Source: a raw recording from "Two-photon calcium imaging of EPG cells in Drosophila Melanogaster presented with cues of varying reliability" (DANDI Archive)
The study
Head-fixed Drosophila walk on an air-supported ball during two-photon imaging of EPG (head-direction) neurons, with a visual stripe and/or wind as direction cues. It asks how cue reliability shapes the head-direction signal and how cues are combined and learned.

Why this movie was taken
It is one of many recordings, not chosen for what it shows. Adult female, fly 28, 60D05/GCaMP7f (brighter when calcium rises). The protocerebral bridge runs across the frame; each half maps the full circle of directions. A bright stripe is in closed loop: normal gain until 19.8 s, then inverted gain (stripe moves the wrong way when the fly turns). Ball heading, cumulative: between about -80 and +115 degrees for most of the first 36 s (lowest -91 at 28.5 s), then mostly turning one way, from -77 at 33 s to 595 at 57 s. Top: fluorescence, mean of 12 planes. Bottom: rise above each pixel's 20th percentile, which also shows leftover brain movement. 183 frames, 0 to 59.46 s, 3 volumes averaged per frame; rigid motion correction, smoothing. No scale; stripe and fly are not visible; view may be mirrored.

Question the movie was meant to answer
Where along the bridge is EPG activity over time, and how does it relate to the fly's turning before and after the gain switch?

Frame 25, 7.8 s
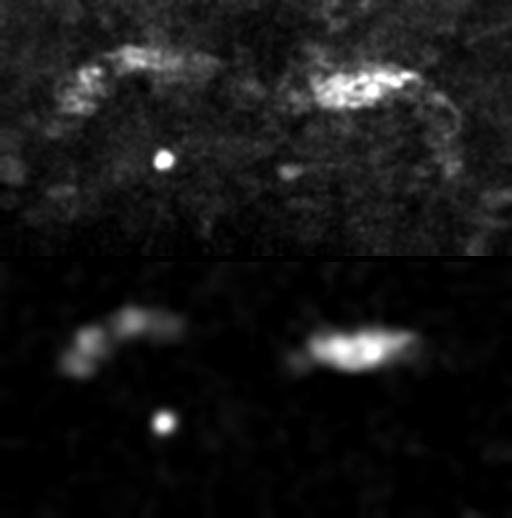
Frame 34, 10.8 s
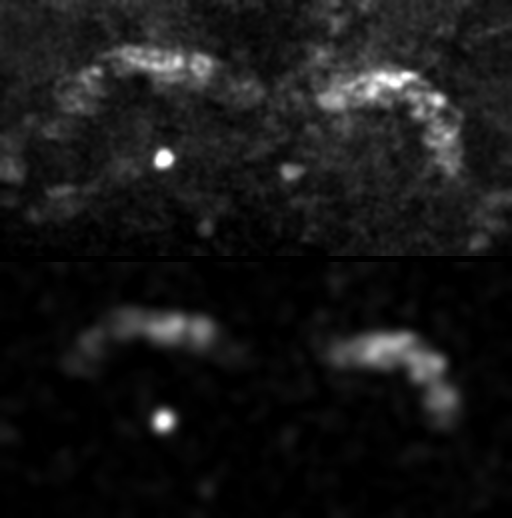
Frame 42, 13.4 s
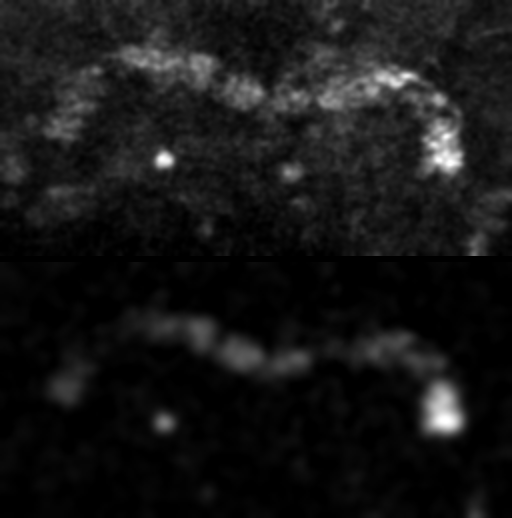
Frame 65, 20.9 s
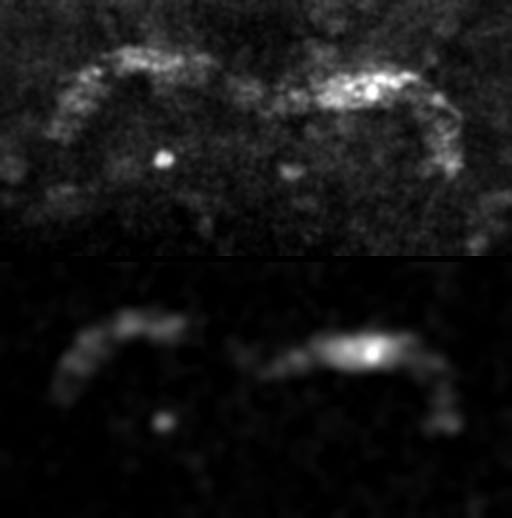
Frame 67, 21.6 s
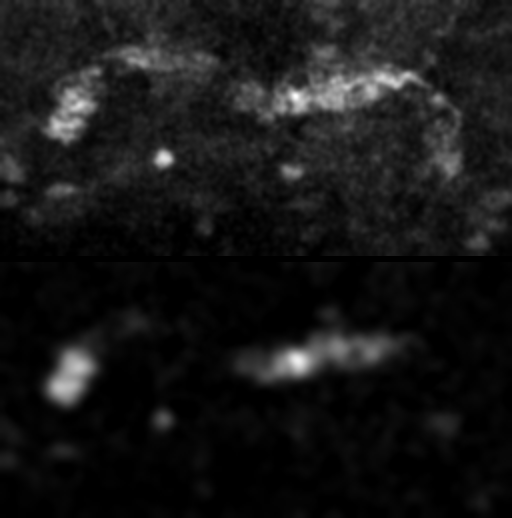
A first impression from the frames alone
The single EPG peak dissolves for about 2 s and re-forms elsewhere at a new offset from heading. Seen: a clear peak at 10.8 s gives way to dim activity along most of the bridge at 11.8 s. A strong peak returns at 13.4 s in the outermost glomeruli of the brighter half, while some dim activity persists to 15.0 s. The re-formed peak lies on the side linked to negative turns although heading rose 81 degrees from 12.0 to 13.5 s. This happened under normal gain, with no programmed cue conflict. At 51.6 s the trail of a fast sweep cleared in about 0.7 s, so GCaMP decay alone is a poor explanation for about 2 s of spread. Inference: competition weakened and the bump was re-selected, perhaps by the stripe. Rapid back-and-forth movement blurred by averaging is the main alternative.

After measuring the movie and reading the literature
Fly compass signal briefly spreads out, then re-forms
In one fly, over about one to two seconds, the single peak of activity in the compass neurons gave way to dim activity along the whole structure, and a peak then re-formed elsewhere, roughly at the alignment with the fly's heading seen several seconds earlier; whether the activity was truly spread out or a peak moved too fast to resolve is not settled.

What would decide the cause could not be run: single volumes aligned to full-rate turning, forward speed and stripe position. What follows is one episode in one fly, with a partial match in 1 of 5 other movies.

EPG neurons normally carry one activity peak per half of the protocerebral bridge, marking heading. Here, 8 s before the gain switch, that peak was replaced by dim activity along the whole bridge. Vector strength fell from about 0.5 to 0.04 at 12.1 s and reached 0.31 at 13.4 s; frames 36-41 are the six least coherent of 183, whatever the baseline or normalisation, and in each half alone. The brightest region dropped to 0.41-0.60 while the dimmest rose to 0.13-0.25, above all frames outside the episode. Total fell only 15-20%. Landmarks and background were ordinary. The observation is confirmed.

At 11.1 s the profile mixed old and future peaks; at 11.4-11.8 s uniform fitted best; then the new peak grew. Calcium decay is too fast to explain this.

Averaging could still have produced it. A narrow bump sweeping about 360 degrees per second, or swinging +/-138 degrees at 1 Hz or faster, would look the same. Clear bumps here moved at most 139 degrees per second, but that figure is limited by the same averaging. Near-constant total, and left and right halves agreeing on a residual phase that moves, also fit a sweep. I put true spreading at about 60%, a sweep at about 30%.

'New offset' needs narrowing. The offset changed by 179 degrees from 10.5 to 13.5 s, the clip's largest 3 s change, but the later mean is only 20-33 degrees from that of the first 4.5-5 s. The bump had failed to follow a 106-degree turn between 4.5 and 10.5 s, so a delayed landmark correction is plausible. It is not shown: a random offset would land this close with probability 0.1-0.2, and the offset wandered before the event. In fly 26 a diffuse spell (4.6-5.9 s) left the offset roughly unchanged, so spreading is not sufficient for re-anchoring. 'Weakened competition' is untested.

The source paper discards poorly fitted time points and shows one example in Extended Data Figure 1, unavailable here. Nearest known results are network gain during reorientation in mice (PMC10060160) and weak or uniform E-PG activity when P-EN drive is reduced (PMC5440168). What remains is a spontaneous spell in an unperturbed fly: a modest new case of a known kind.

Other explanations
1. One narrow bump sweeping fast, blurred by 3-volume averaging and GCaMP decay (about 30%). FOR: total nearly kept; halves agree on a moving residual phase; frame 36 is brightest near phase 0, which is neither old nor new position. AGAINST: with decay 0.4 s it needs about 360 deg/s of sustained rotation, or swings of +/-138 deg at 1 Hz or faster for six frames; frame-to-frame steps with clear bumps reach 139 deg/s at most, and net heading change was -34 then +81 deg per 1.5 s. Those observed speeds are themselves limited by averaging, and omit the unclear jumps at 21 and 51.5 s, so they are not a hard ceiling.
2. Old bump fading while a new one grows. Fits 11.1 s, and 12.1-13.1 s only with a uniform part; fails at 11.4-11.8 s. May be part of the event.
3. Behavioural pause or state change lowering bump strength (about 10% as the whole account; cannot be tested). AGAINST: at 17.0 s total is lower (37 against 52-65 raw units) yet vector strength is 0.62.
4. Focus or brain movement (about 3%): checks ordinary; only the mean of 12 planes was available, so axial movement is tested indirectly.
5. GCaMP decay trail alone (under 3%): one-frame decay to about half or less.

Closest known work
PMC10060160 (opened, passages): nearest for the phenomenon. Mouse thalamic head-direction cells vary along a second 'network gain' dimension under cue conflict and ambiguity, which predicts realignment dynamics. Same: a second variable besides direction, tied to reorientation. Differs: mouse, imposed landmark shifts, gain (total activity) rather than flattening with total nearly kept.
PMC5440168 (opened, passages): nearest in fly. Blocking P-EN output makes the E-PG bump weaker and more variable; model activity is relatively uniform when P-EN to E-PG efficacy is near zero; cue jumps can reset the bump (cited there); low vector-amplitude turns excluded. Differs: perturbation or model, not spontaneous.
PMC12321575 (opened, passages): source; poor-fit time points discarded.
PMC9729112 (opened, passages): bump amplitude rises with rotational speed.
PMC12724720 (opened, passages): phase deviations between two populations at low vector magnitude treated as likely noise.
PMC13450861 (opened, passages): model in which a bump becomes less precise through rapid fluctuations; resembles the sweeping rival.
LEFT AS NEW: only a spontaneous 1-2 s spell of near-uniform signal under normal gain in a fly, with a large offset change in 1 of the 2 spells found.

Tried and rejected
Motion, focus, duplicate-frame and background checks: no cause found. Normalisation or one-half artefact: rejected, same six frames lowest in all 9 settings and both halves. Calcium trail: rejected. Pure old/new mixing: fails at 11.4-11.8 s. Single moving bump: disfavoured, not rejected. 'Return to the earlier offset' as established: rejected, chance about 0.1-0.2. A vector-strength threshold alone gave a long run in fly 24 (7.5-12.7 s), but frames show focal activity with part of the bridge missing, so not counted. Short low-strength frames in fly 23 look like fast sweeps. Ten literature searches found no report of such an episode; early papers on fly bump jumps were not retrieved, so absence is weak evidence.

